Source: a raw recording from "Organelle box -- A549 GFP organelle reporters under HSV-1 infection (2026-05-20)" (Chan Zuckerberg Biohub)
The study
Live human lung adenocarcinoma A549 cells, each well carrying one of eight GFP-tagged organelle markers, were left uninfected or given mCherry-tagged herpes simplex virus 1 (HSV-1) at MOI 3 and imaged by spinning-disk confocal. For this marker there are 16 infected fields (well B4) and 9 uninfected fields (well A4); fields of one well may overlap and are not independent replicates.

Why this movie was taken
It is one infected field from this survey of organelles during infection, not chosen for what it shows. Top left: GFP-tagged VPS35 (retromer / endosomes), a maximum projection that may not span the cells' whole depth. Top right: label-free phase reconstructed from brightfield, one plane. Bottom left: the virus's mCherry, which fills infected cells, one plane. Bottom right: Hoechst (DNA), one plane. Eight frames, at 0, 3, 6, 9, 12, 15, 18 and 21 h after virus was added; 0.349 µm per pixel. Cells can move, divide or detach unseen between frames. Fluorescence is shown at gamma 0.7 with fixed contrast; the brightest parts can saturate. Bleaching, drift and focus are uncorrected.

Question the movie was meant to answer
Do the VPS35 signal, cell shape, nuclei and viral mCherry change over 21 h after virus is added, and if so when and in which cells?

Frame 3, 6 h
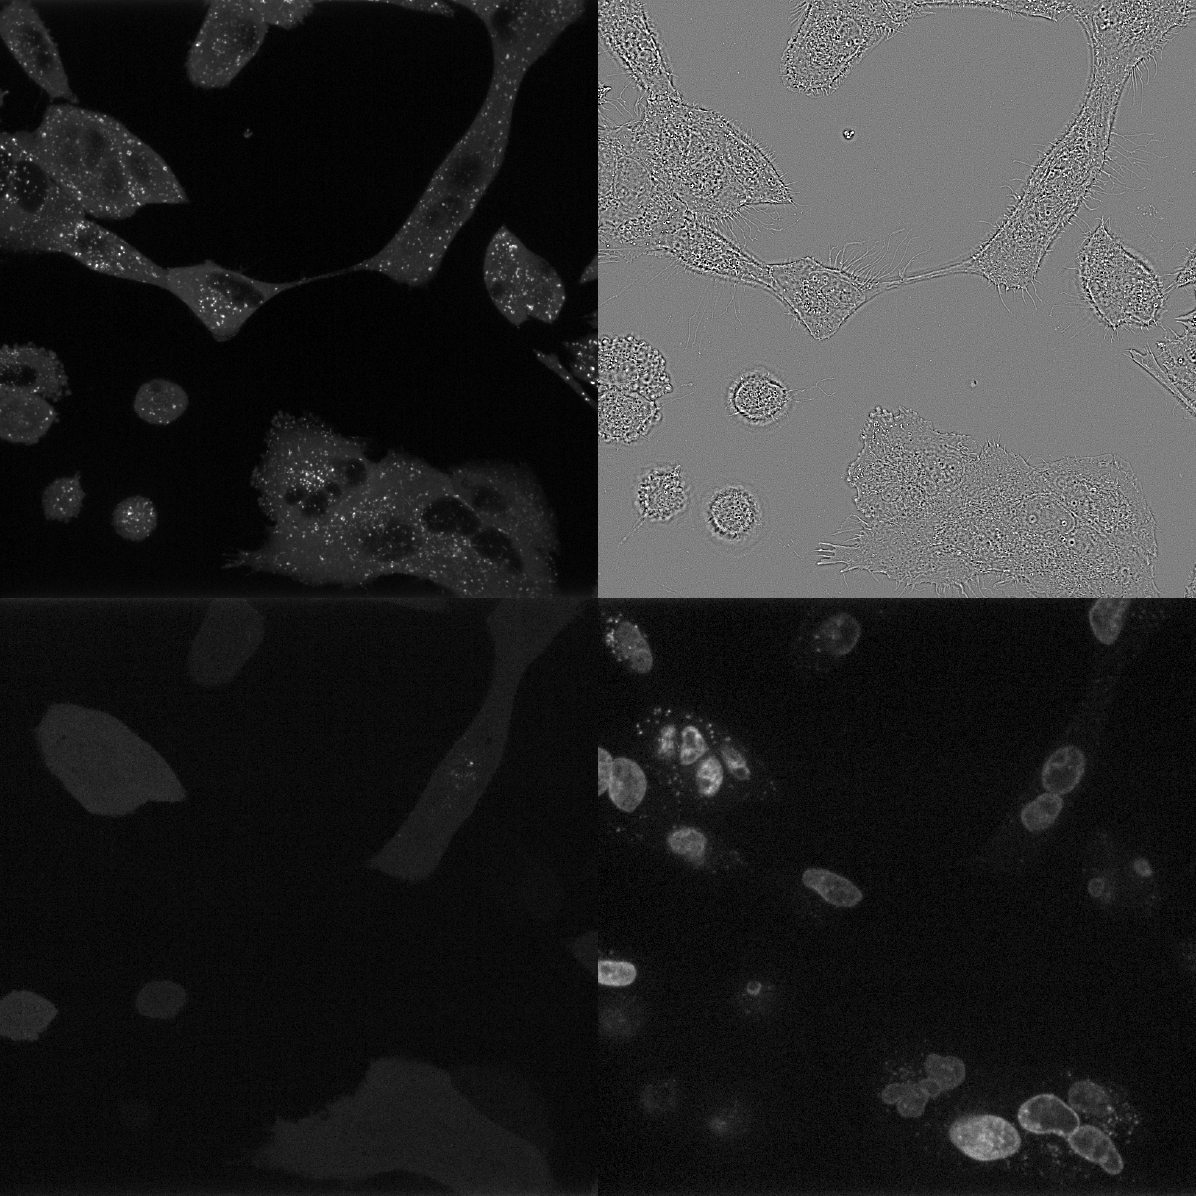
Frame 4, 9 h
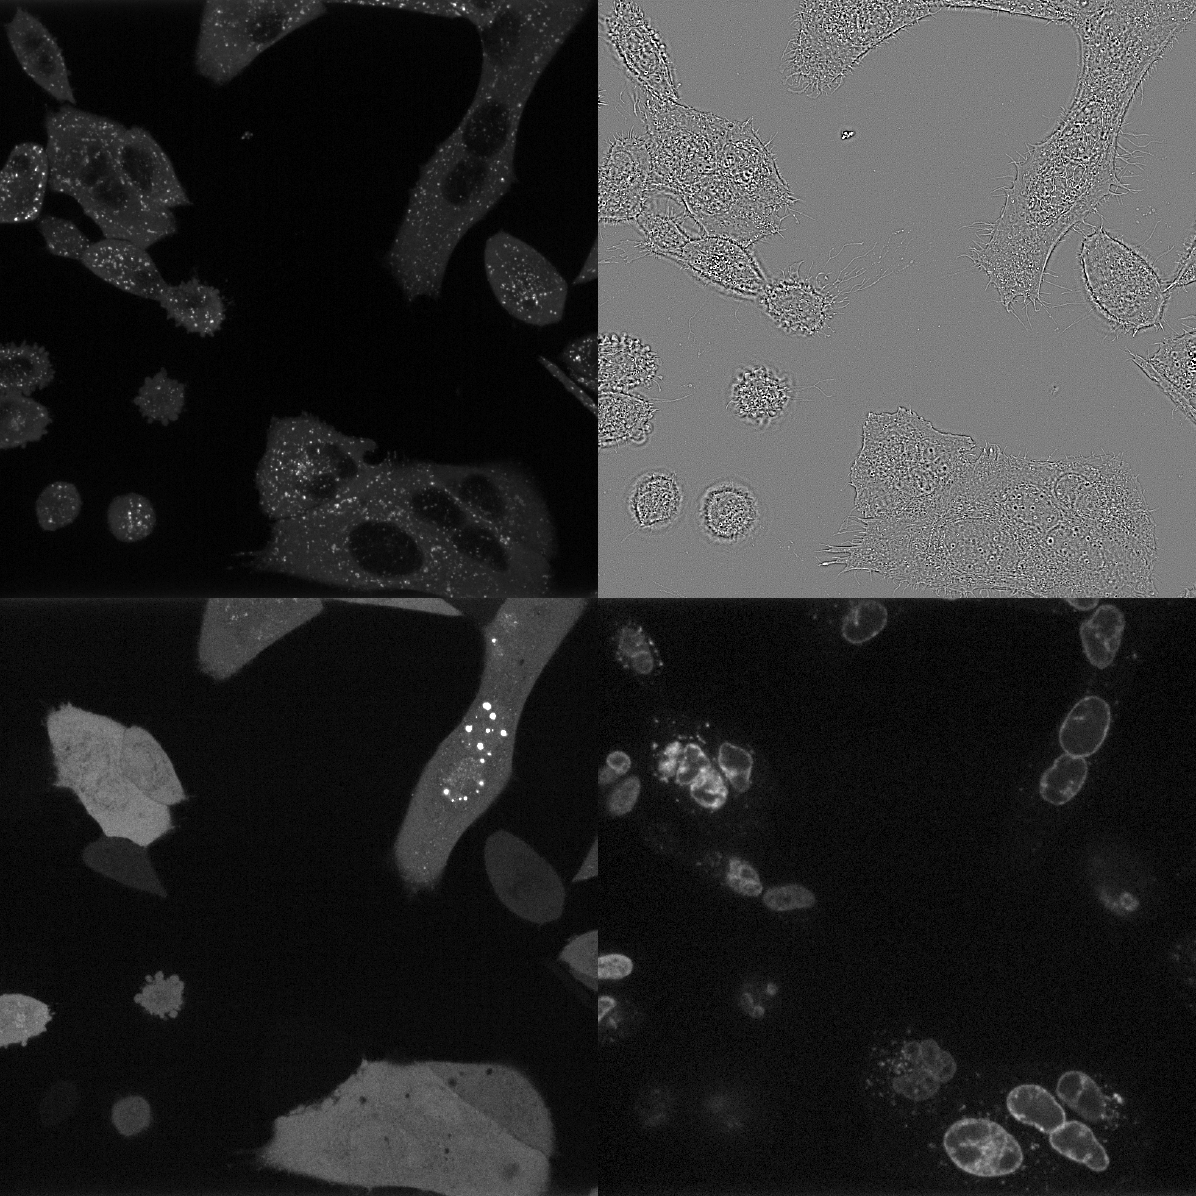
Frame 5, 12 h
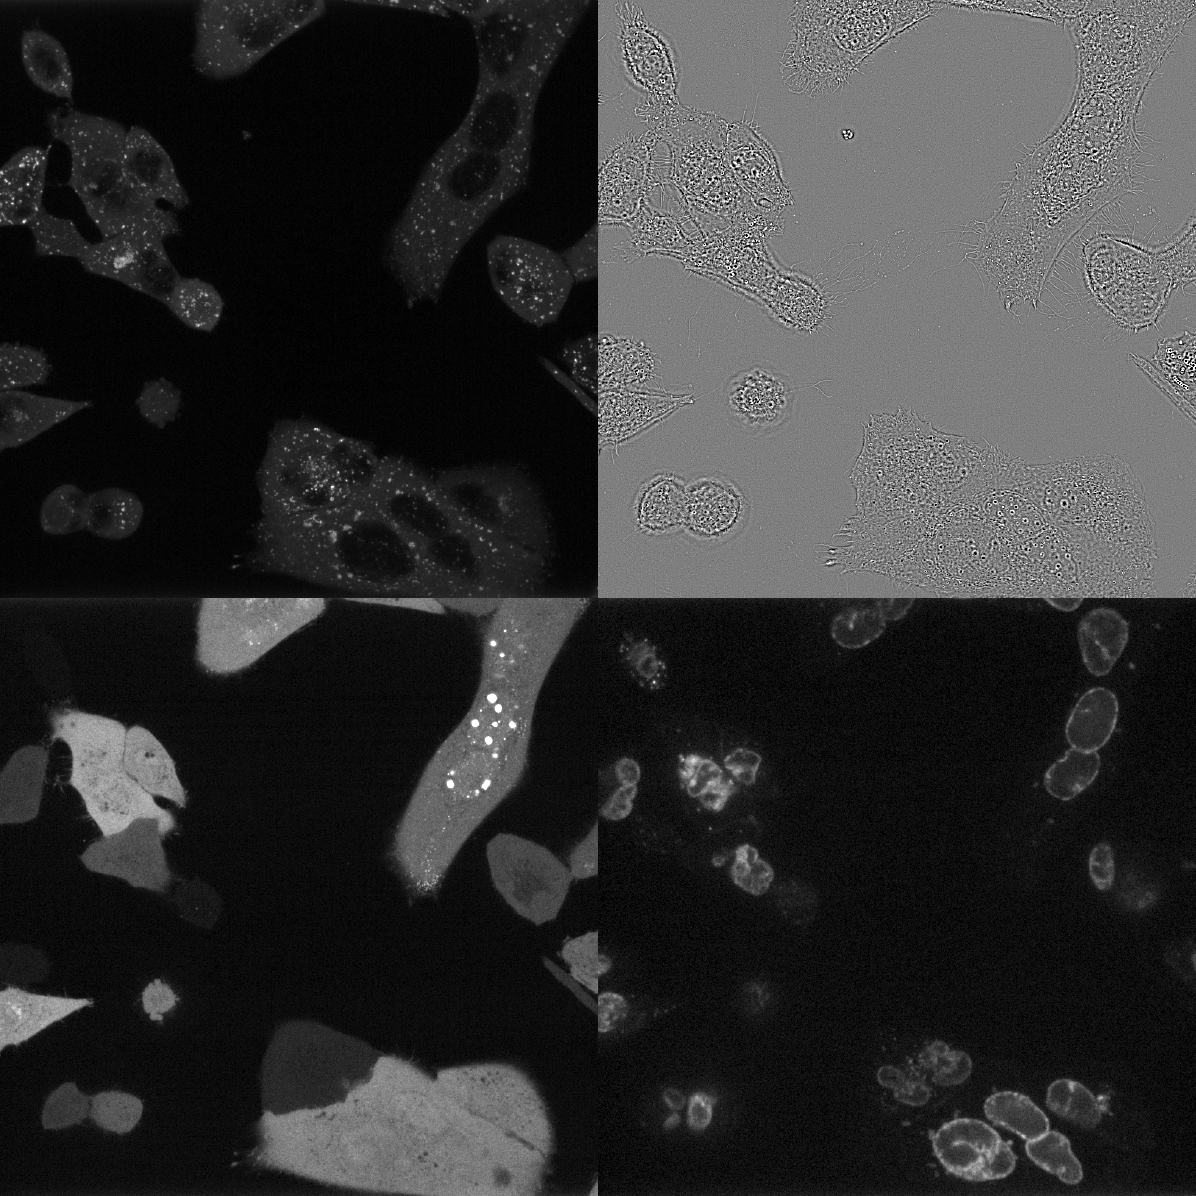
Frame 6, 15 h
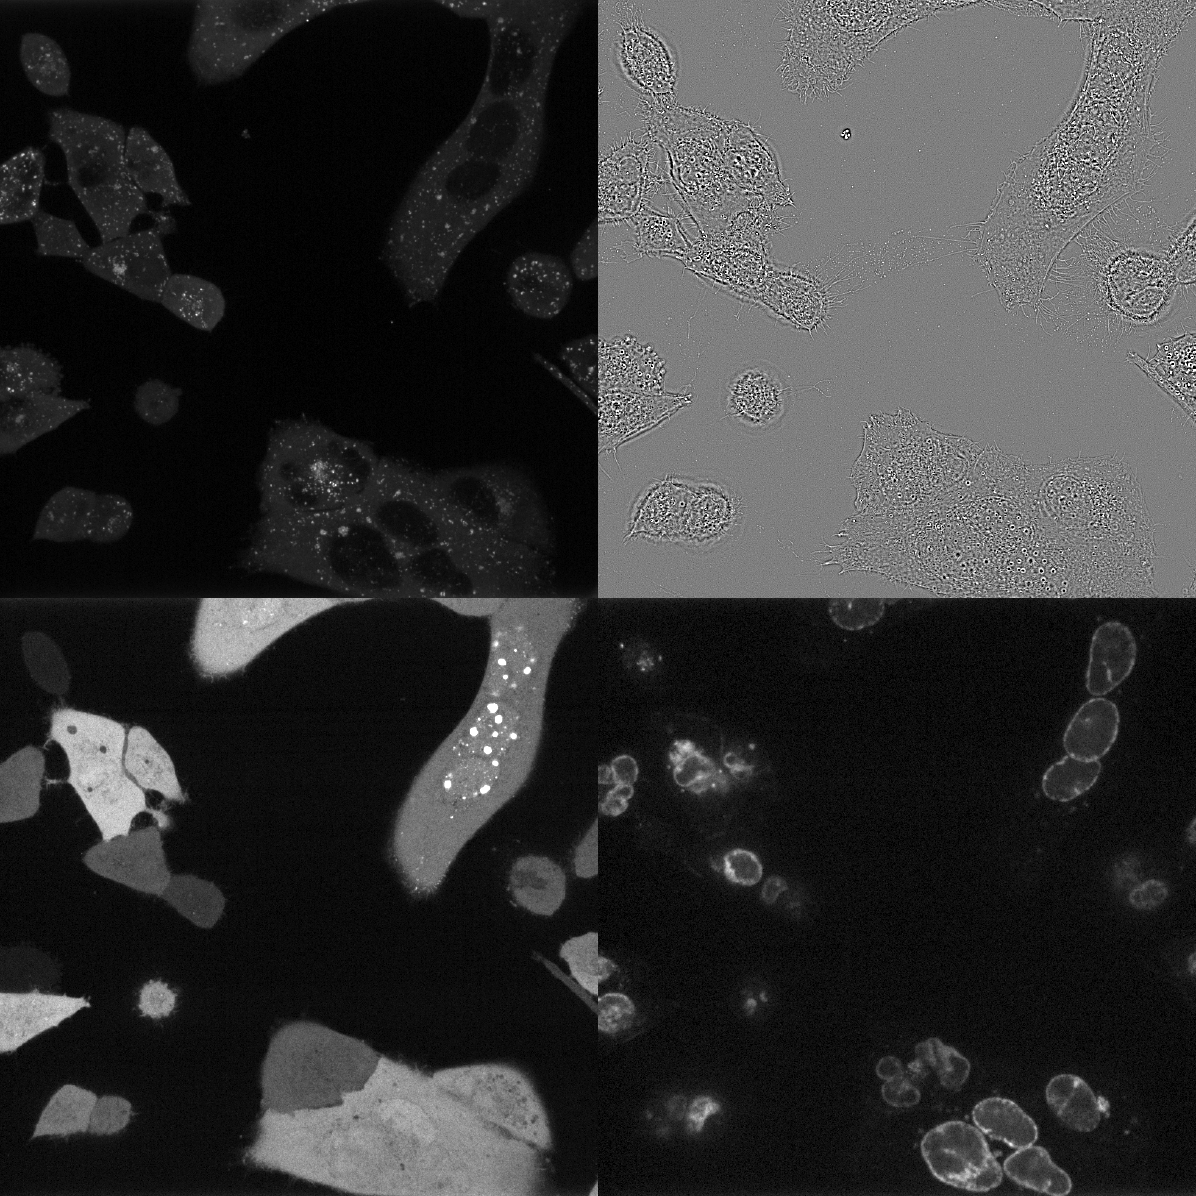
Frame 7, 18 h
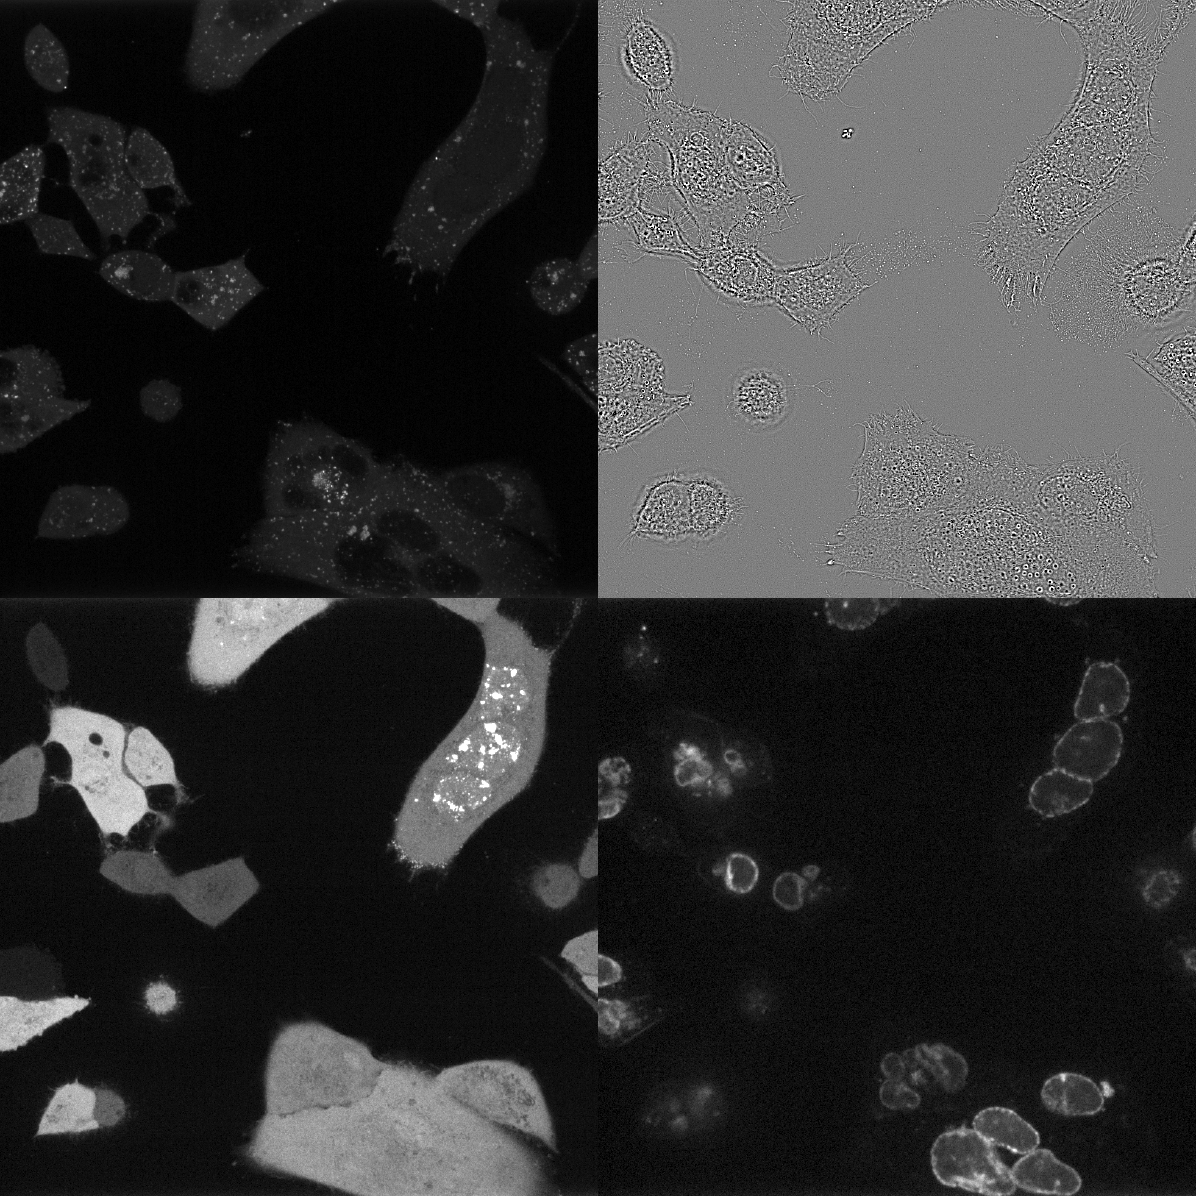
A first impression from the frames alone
MCherry bodies change from a few large round bodies to irregular clumps, then to many small bodies that spread past the nuclei. Seen: faint mCherry puncta appear in the strand at 6 h and grow into large round bodies at 9-15 h, mostly within the Hoechst outlines. They become irregular clumps at 18 h. At 21 h there are many small round bodies, with about a quarter of their area outside the outlines against roughly a seventh at 18 h. Established: HSV-1 capsids assemble in the nucleus, then mature in the cytoplasm. Inference: the bodies could be viral assemblies breaking up and leaving, or a reporter condensate that dissolves and re-forms when the nuclear environment changes. Plain growth or coarsening would not give this late reversal from few large to many small bodies.

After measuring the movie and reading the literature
Viral nuclear bodies scatter in one leaky cell
In one herpes-infected cell with three nuclei, a few large bright viral-reporter bodies turned ragged in the same 3-hour interval in which a normally excluded green protein spread into all three nuclei, and three hours later hundreds of small bodies were seen, some outside the nuclei; none of three other infected fields showed the whole sequence.

The observation holds in one strand; the mechanism is untested, and the whole sequence was absent from all three other infected fields opened.

HSV-1 assembles capsids in the nucleus, where tagged viral proteins can also pile up. In this three-nucleus strand, mCherry puncta at 6 h became large compact bodies at 9-15 h, mostly inside the Hoechst outlines. They were ragged at 18 h; at 21 h hundreds of small bodies were present. Spot counts go 24, 54, 61, 117, 295 from 9 to 21 h and rise in each of three nuclei. Solidity falls 0.94, 0.82, 0.75 at 15, 18, 21 h, and the area outside nuclei rises from 2-6% to 17-20% between 18 and 21 h. A fall in size below 15 h appears only at the strictest threshold. mCherry is one plane, so bodies moving in depth could contribute, although Hoechst rims stay equally sharp.

The GFP channel adds a fact the first reader missed. VPS35-GFP was excluded from all three nuclei at 15 h (0.34-0.44) and nearly level at 18 h (0.80-0.90), while 0 of 3 other excluding nuclei in the field changed. GFP spots over the nuclei also vanished, so the maximum projection alone is a poor explanation. Bodies turned ragged in that same interval. I infer a late loss of the nuclear barrier, with the bodies remodelled around the same time. Which came first, and whether one causes the other, cannot be told at 3 h spacing.

Much speaks against a general rule. Elsewhere, body-bearing excluding nuclei jumped in only 1 of 11 nucleus-intervals; 6 of 7 jumps in infected nuclei were in nuclei without bodies; 1 of 49 control intervals jumped too. A spindle cell in field_B_4_6 lost exclusion between 12 and 15 h, but its bodies were already irregular and never dispersed. In field_B_4_10 bodies coarsened and were ragged while exclusion persisted. All infected fields share one well.

The main rival, late accumulation of new small bodies beside the old, is nearly as likely: total body signal keeps rising, and saturation of the early bodies blocks a conservation test. Ordinary egress alone is weaker, as 255 of 295 spots remain within nuclear outlines.

No paper accompanies the data. The nearest opened paper, PMC3432071, reports nuclear aggregates of tagged VP26; PMC6584977 reports late envelope and pore impairment. What is left as new is the late change to many small bodies coinciding with loss of GFP exclusion, in one strand, not found in a limited search.

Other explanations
1. New small bodies or capsid clusters accumulate late in parallel, without break-up of the old (about 35%). For: body excess keeps rising, 503 > 721 > 876 in nuclei plus 209 outside; small spots rise from 9 h; size at lower thresholds does not fall below 15 h. Against: at the looser threshold spots over 2 um fall 39 > 17 and old positions are lost in 2 of 3 nuclei. Can coexist with the reading above.
2. Ordinary capsid egress through an intact envelope (about 8%). For: mCherry dots at the cell margin from 12 h. Against: 255 of 295 spots at 21 h are within nuclear outlines; GFP exclusion is lost in 3 of 3 nuclei.
3. Focal-plane change or nuclear rotation (about 8%). For: single mCherry plane; 1.5 px blur erases the count difference. Against: constant rim sharpness; other nuclei in the field keep GFP exclusion.
4. Lysosomal mCherry or debris (about 3%). Against: bodies mainly within nuclear outlines. No lysosome label, so untested.
5. Display saturation (about 1%). It cannot create separate spots.

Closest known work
Nearest: PMC3432071 (opened by passages). Tagged capsid protein VP26 forms nuclear aggregates in HSV-1 infection, depending on tag, cell type and time, occasionally seeming to consist of smaller entities; many lack capsids; compared with 'assemblons'. Same: large fluorescent nuclear bodies. Left as new: the late change to many small bodies in one live cell, and its coincidence with loss of GFP exclusion; the passages read describe neither. The tag here is unnamed.
PMC6584977 (opened by passages): EM of HSV-1-infected Vero cells at 9-24 h, pore dilation, envelope impairment, enlarged nuclear surface, capsid release through it; cites earlier reports of envelope breakdown. Same: late barrier damage, nuclear enlargement. Differs: fixed cells, no live leak readout, no reporter bodies. Barrier loss itself is therefore not new.
PMC12262588 (preprint, opened by passages): HSV-1 fluidises the nucleus early and favours condensate coalescence; opposite direction.
PMC7948757 (opened by passages): live staging; the fragmentation is of Golgi.
PMC12716837 (opened by passages): eYFP-VP26 puncta, nucleus and cytoplasm, fixed time.
PMC8673650, PMC8123221 (abstracts only): capsid motion and chromatin; ICP4 liquid-like compartments.

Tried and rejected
- Nucleus-by-nucleus GFP ratio over all cells: ratios above 0.75 occur in many nuclei even at 3 h, because of the maximum projection and overlapping cells. Not used for prevalence.
- Jump test on tracked nuclei: jumps from <0.65 to >0.75 in 7 of 43 infected and 1 of 49 control nucleus-intervals (12-21 h). Not checked one by one, some with very low mCherry; the same nucleus can count more than once. It did not capture the strand, whose nuclei merge, so the strand was measured by hand-placed discs.
- First strand mask leaked into a neighbour; replaced by a hand polygon.
- Largest-object list includes bright neighbouring cytoplasm; discarded.
- Automatic body measures for field_B_4_10's large cell at 18-21 h are contaminated; its coarsening is judged by eye.
- Mass conservation: blocked by saturation.
- Projection/excerpt: mCherry and Hoechst are single planes, so bodies moving in depth could alter counts; GFP is a maximum projection, which could blur exclusion, but 0 of 3 other excluding nuclei changed and the overlying GFP spots vanished. Eight frames hide everything within 3 h.

